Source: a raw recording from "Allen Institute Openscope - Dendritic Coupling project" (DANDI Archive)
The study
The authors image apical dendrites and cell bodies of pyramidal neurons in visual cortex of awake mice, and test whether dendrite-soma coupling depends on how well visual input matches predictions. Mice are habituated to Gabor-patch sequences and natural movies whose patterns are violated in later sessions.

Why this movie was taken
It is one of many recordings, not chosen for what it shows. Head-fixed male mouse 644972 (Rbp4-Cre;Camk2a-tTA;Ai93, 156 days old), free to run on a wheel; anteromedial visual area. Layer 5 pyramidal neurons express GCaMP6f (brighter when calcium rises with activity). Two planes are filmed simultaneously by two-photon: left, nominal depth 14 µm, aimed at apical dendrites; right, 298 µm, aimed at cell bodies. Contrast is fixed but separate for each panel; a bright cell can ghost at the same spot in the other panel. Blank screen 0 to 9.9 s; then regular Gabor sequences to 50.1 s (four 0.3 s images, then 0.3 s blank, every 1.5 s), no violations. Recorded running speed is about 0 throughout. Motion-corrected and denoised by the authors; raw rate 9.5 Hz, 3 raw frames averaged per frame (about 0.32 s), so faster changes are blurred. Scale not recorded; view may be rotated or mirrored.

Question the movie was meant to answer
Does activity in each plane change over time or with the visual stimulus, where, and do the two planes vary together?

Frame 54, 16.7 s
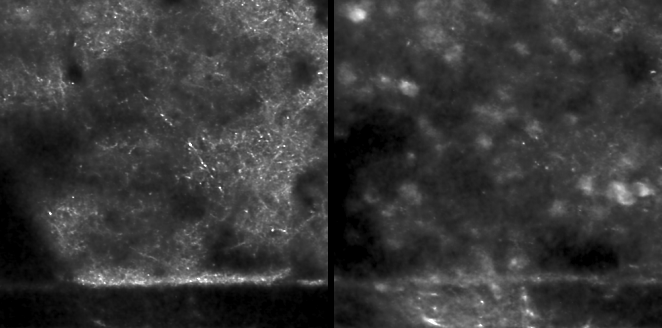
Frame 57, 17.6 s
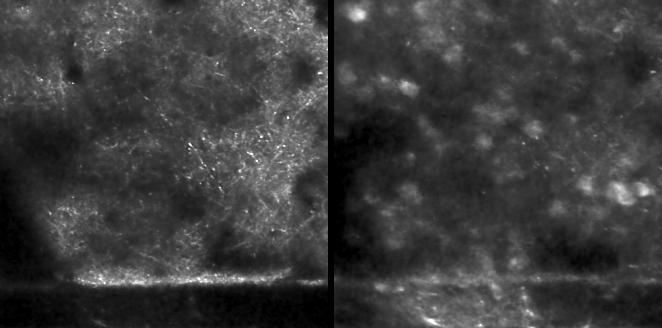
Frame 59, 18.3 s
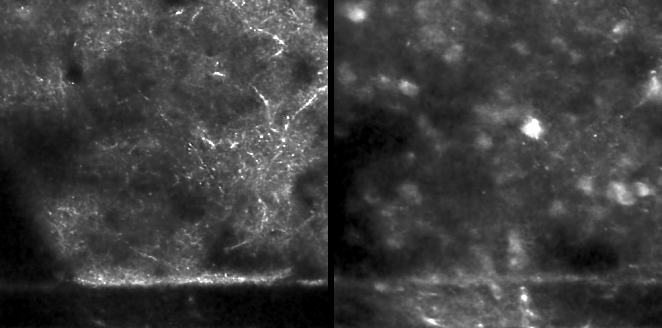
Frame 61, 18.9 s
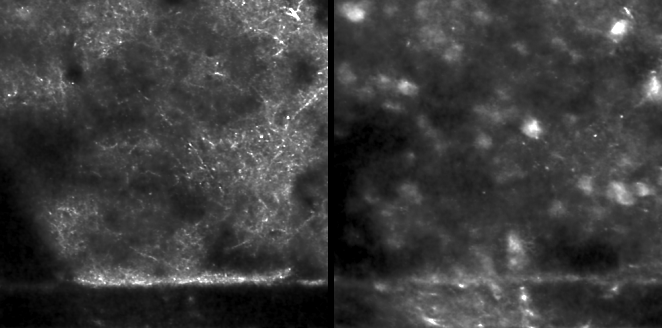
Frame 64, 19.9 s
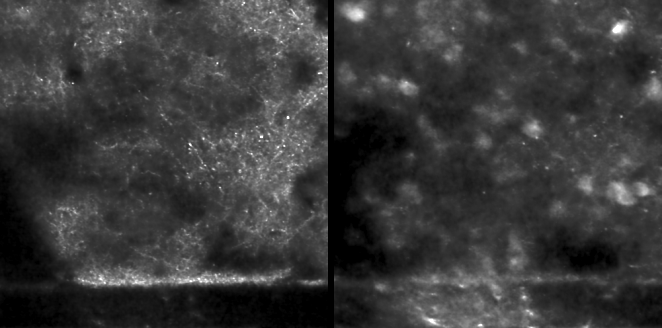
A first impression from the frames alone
A beaded tuft process keeps reactivating as a unit without a consistent somatic partner. Seen: the chain and its companion rise and fall together in about seven episodes (about 14 to 17, 20.8, 24, 26.8, 29.6, 35 and 42 s). The first lasts over 2 s. No chain episode was noted during the 9.9 s blank, and four mid-movie episodes are roughly 3 s apart, close to two Gabor cycles. Known: most L5 tuft transients accompany parent-soma activity, and a GCaMP6f signal lasting over 2 s needs repeated calcium entry. Inference: this could be one tuft whose soma is out of view, a labelled beaded axon, or branch-restricted calcium events. At this event rate, silence during the blank could easily be chance. The rise at 20.2 s precedes the expected sequence onset, which argues against simple locking.

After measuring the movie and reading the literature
Flashing beaded thread is probably an axon
A long row of ten dots in the surface layer of a mouse's visual cortex flashed together in eight episodes while none of 60 bright spots measured below followed more than three, most probably because the row is a passing nerve output fibre, though an interrupted view of a thin dendrite is not ruled out.

The test that would decide what this structure is, tracing it through a z-stack, cannot be run on this movie. The co-activity is firm; the identity is a judgement.

The first reader saw a beaded chain and a companion segment flash together about seven times. That is correct, and the structure is larger than described: ten beads on one nearly straight line about 210 px long in a 328 px field. All ten correlate at 0.70 to 0.94, while none of 75 nearby puncta exceeds 0.47 with the chain. There are eight peaks between 14.5 and 42.2 s, riding on a raised level.

The clip averages three raw frames and is denoised. That can blur timing and smooth traces, but would not by itself make ten separated points rise together while their neighbours do not. Shifts are about 0.03 px and local structure is steady at the peaks. A thin optical section could break a continuous process into beads, and this remains the main doubt.

I favour a labelled axon with boutons (about 0.7). In 7 of 7 single episodes most of the traced path is dark, 64 to 74%, against 0 to 41% in ten dendrite-like segments from five movies. One comparison goes against me: a row of larger blobs at 46.8 s, probably a dendrite crossing the plane, scores 64%. So gaps do not prove an axon, and an interrupted dendrite with an out-of-view soma keeps about 0.25. Small beads and a straight course favour the axon.

The missing soma is as reported: of 60 bright deep-plane spots, none follows four or more of the eight episodes, and the one that follows three is within chance. The same test finds a best match of 0.70 for one known dendrite but only 0.46 for another, so it can miss partners. The strongest deep-plane pixels lie under the beads, as crosstalk would. An axon explains the absence, since Rbp4-Cre neurons project widely in cortex; spike trains would explain episodes beyond 2 s, untested here.

The trace is flat in the blank and rises about a second after the Gabors appear, but there is one onset, no phase preference, and it ends while Gabors continue. Visual drive is untested. The row was not active as a unit at the same site in 0 of 2 other sessions of this mouse.

No paper on this dataset was found. The nearest opened paper, PMC6974354, already reports that branch-specific tuft events are rare and warns about axon contamination. What is left is one probable example in area AM, and a modest caution: a tuft-plane region without a somatic partner may not be a dendrite of any cell in view.

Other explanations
1. Thin tuft dendrite seen interrupted, with its soma outside the field or depth (about 0.25). For: same label; L5 tuft branches co-vary at r about 0.92; the 46.8 s row shows that an interrupted row need not be an axon. Against: smaller beads and a straighter course (seen, width not measured for that row).
2. Dendrite-restricted calcium events with the soma in view and silent (about 0.04). For: 0 of 60 deep spots follow four or more of 8 episodes. Against: nearly all tuft events are seen in the soma and about 3% of transients are branch-specific; an axon or an out-of-view soma suffices. The soma test has limited power: two dendrites active at 18.3 s reach best r 0.70 and 0.46, and the 46.8 s row 0.56 to 0.58, against 0.45 for the chain.
3. Motion, focus, denoising or crosstalk artefact (about 0.01). Against: shift SD 0.03 px; local structure steady at peaks, r 0.85 to 0.96; controls do not follow; the ghosts are in the deep plane under the beads.
4. Stimulus-driven activity, compatible with any of 1 or the axon. One onset 0.8 to 1.1 s after the Gabors start; it ends while they continue; no phase preference. Cannot be settled.

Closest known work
Nearest: PMC6974354 (opened in passages), V1 L5 tuft, trunk and soma. Same: co-active processes in L1 imaged with GCaMP6. Differs: sparse, reconstructed neurons. It reports tuft-wide coupling (r 0.92, 3% branch-specific) and warns that contamination from axons or dendrites of other labelled neurons can be mistaken for local dendritic activity. Left as new: only one probable example in area AM of this dense line.
PMC6664352 (opened in passages): review; bouton calcium reports afferent spiking.
PMC12488484 (opened in passages): boutons on one corticostriatal axon share most transients (about 65 to 80%) but not all; striatum, motor learning.
PMC11469677 (opened in passages): Rbp4-Cre L5 axons reach many cortical areas; layer-1 label described as likely axonal or dendritic; anatomy from somatosensory cortex.
PMC10860604 and PMC10192216 (opened in passages): same line and stimulus family in V1, dendritic ROIs.
PMC10244179 (not opened): feedback to V1 engages active dendrites.

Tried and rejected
Gap structure as proof of an axon: my first comparison used five path measurements on dendrite segments and looked decisive; the 46.8 s row broke it, so the axon probability came down from 0.85 to 0.7.
Segment-specific amplitude: the upper beads looked weak at 26.8 to 35 s, but middle beads are clipped at every episode and an estimate from mostly unclipped flanking pixels gives permutation p 0.25.
Episodes spaced at two Gabor cycles: intervals 3.5, 2.5 and 2.8 s; rise phases modulo 3 s give R 0.47 for n=8, not significant by my estimate.
Deep-plane correlation maxima as partners: they lie under the beads, so crosstalk is likely.
Automatic search for similar rows elsewhere: it recovers this one (9 puncta, null maximum 6) but is not specific enough.
Silence in the blank as visual drive: one onset, no repeat.

